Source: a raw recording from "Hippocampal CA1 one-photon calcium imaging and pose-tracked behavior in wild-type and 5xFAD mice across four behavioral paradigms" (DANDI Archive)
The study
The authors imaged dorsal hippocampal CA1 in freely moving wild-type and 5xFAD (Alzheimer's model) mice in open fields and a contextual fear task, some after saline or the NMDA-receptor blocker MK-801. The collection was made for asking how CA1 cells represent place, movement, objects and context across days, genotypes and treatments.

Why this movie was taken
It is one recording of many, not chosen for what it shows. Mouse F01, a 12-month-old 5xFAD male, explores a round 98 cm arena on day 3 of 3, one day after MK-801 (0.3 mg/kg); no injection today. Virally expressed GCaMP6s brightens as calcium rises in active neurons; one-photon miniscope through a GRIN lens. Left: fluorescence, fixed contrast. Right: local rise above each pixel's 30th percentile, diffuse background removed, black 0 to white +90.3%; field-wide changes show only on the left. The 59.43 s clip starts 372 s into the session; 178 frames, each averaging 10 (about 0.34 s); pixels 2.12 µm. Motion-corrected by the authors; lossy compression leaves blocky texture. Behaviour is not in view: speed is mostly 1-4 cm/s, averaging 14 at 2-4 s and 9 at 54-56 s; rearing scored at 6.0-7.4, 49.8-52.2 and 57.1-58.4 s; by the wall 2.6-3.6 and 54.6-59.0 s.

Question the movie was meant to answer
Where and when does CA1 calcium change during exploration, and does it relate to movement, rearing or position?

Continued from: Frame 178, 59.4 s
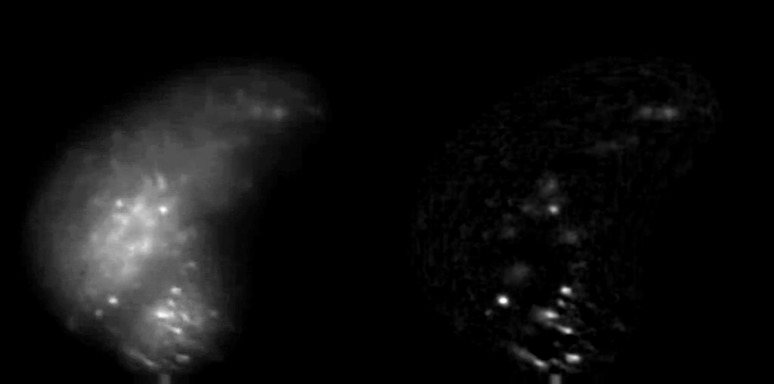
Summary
CA1 cells fire bursts when CA3, entorhinal and local inputs drive them. Calcium then enters, and GCaMP6s brightens within about a second and fades over several. Most of these cells are probably pyramidal, but the movie does not report cell type and the CAG promoter is not restricted to them. Activity passed between small groups while most cells stayed near baseline, and the same cells returned. The cell beside the elongated structure fired during the wall run (3.7 s), during slow walking (22.5 s) and in the second rear (50.4 s). The bright low patch soma fired six times (near 6.7, 13.1, 21.8, 32.6, 38 and 53 s). A compact spot rose in the first rear (6.4 s) and just before the second (48.7 s). The post-rear cell fired at 7.7 s and again in the second run (54.7 s). An outer lower cell stepped up at 45.5 and 49.4 s. Field-wide glow was highest from 48.5 to 51 s. Lower-edge structures were brightest but often changed shape, so activity and tissue displacement or refocusing remain mixed there.

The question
This movie answers partly. It shows where and when: local events return at positions stable to about 2 µm in the crowded patch. The lower-edge cluster is unreliable, because its layout changes through the clip, most from about 40 s. Running is not a sufficient explanation: glow rose in the first run (3.7 s), but also with the first rear, near 16 and 44 s during slow walking, and most around the second rear (about 38% above mid-clip), with no clear field-wide rise in the second run. Focus or blood volume could contribute. Event onsets, leaving out the lower-edge cluster, were denser around rears: 17 of 44 fell between 1.5 s before a rear and its end, where about 7 would be expected by chance. That window was chosen afterwards, there were only three rears, and the third overlapped wall visiting, so it is suggestive. Several onsets led the second rear, so the scored rear did not cause them. Strong events also came during slow walking, so neither running nor rearing is required. Position is essentially untested: only wall proximity is known, with two visits. Genotype and drug effects cannot be judged from one recording.

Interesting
1. One compact spot fired around the first two rears (6.4 and 48.7 s) with no clear event between them, and a blurred neighbour was raised after the first rear, from 45.3 s through the second, and around the third. In rats, silencing dorsal hippocampus during rearing impairs spatial memory (PMC10105745), so rear-linked firing is plausible. Confidence is low: three rears, onsets that vary from before to after, and tilt that could refocus tissue. Align extracted traces to many rears and head-tilt data, compared with shuffled times.

2. The tip pair rose together near 15, 38 and 55 s, the first two times with the outer member about half as strong as the inner. They could be two cells sharing input or parts of one out-of-focus cell. A third source between them, nearer the outer, fired alone at 42.6 s and joined at 56.7 s, so at least two cells lie there. I am confident of the repeats, less so of an assembly. Test correlations after neuropil subtraction, across the session and under two-photon imaging.

3. Transients decayed slowly, with a median half-decay near 3 s and up to 6-7 s in the post-rear cell. A wild-type recording measured the same way gave a similar median, so slow decay alone points neither to 5xFAD calcium clearance nor to continued firing; the outer lower cell's apparent plateau was display clipping. Confidence in the mechanism is low, because spike trains are unknown. Compare decay after isolated bursts across many mice, with simultaneous spike recording.

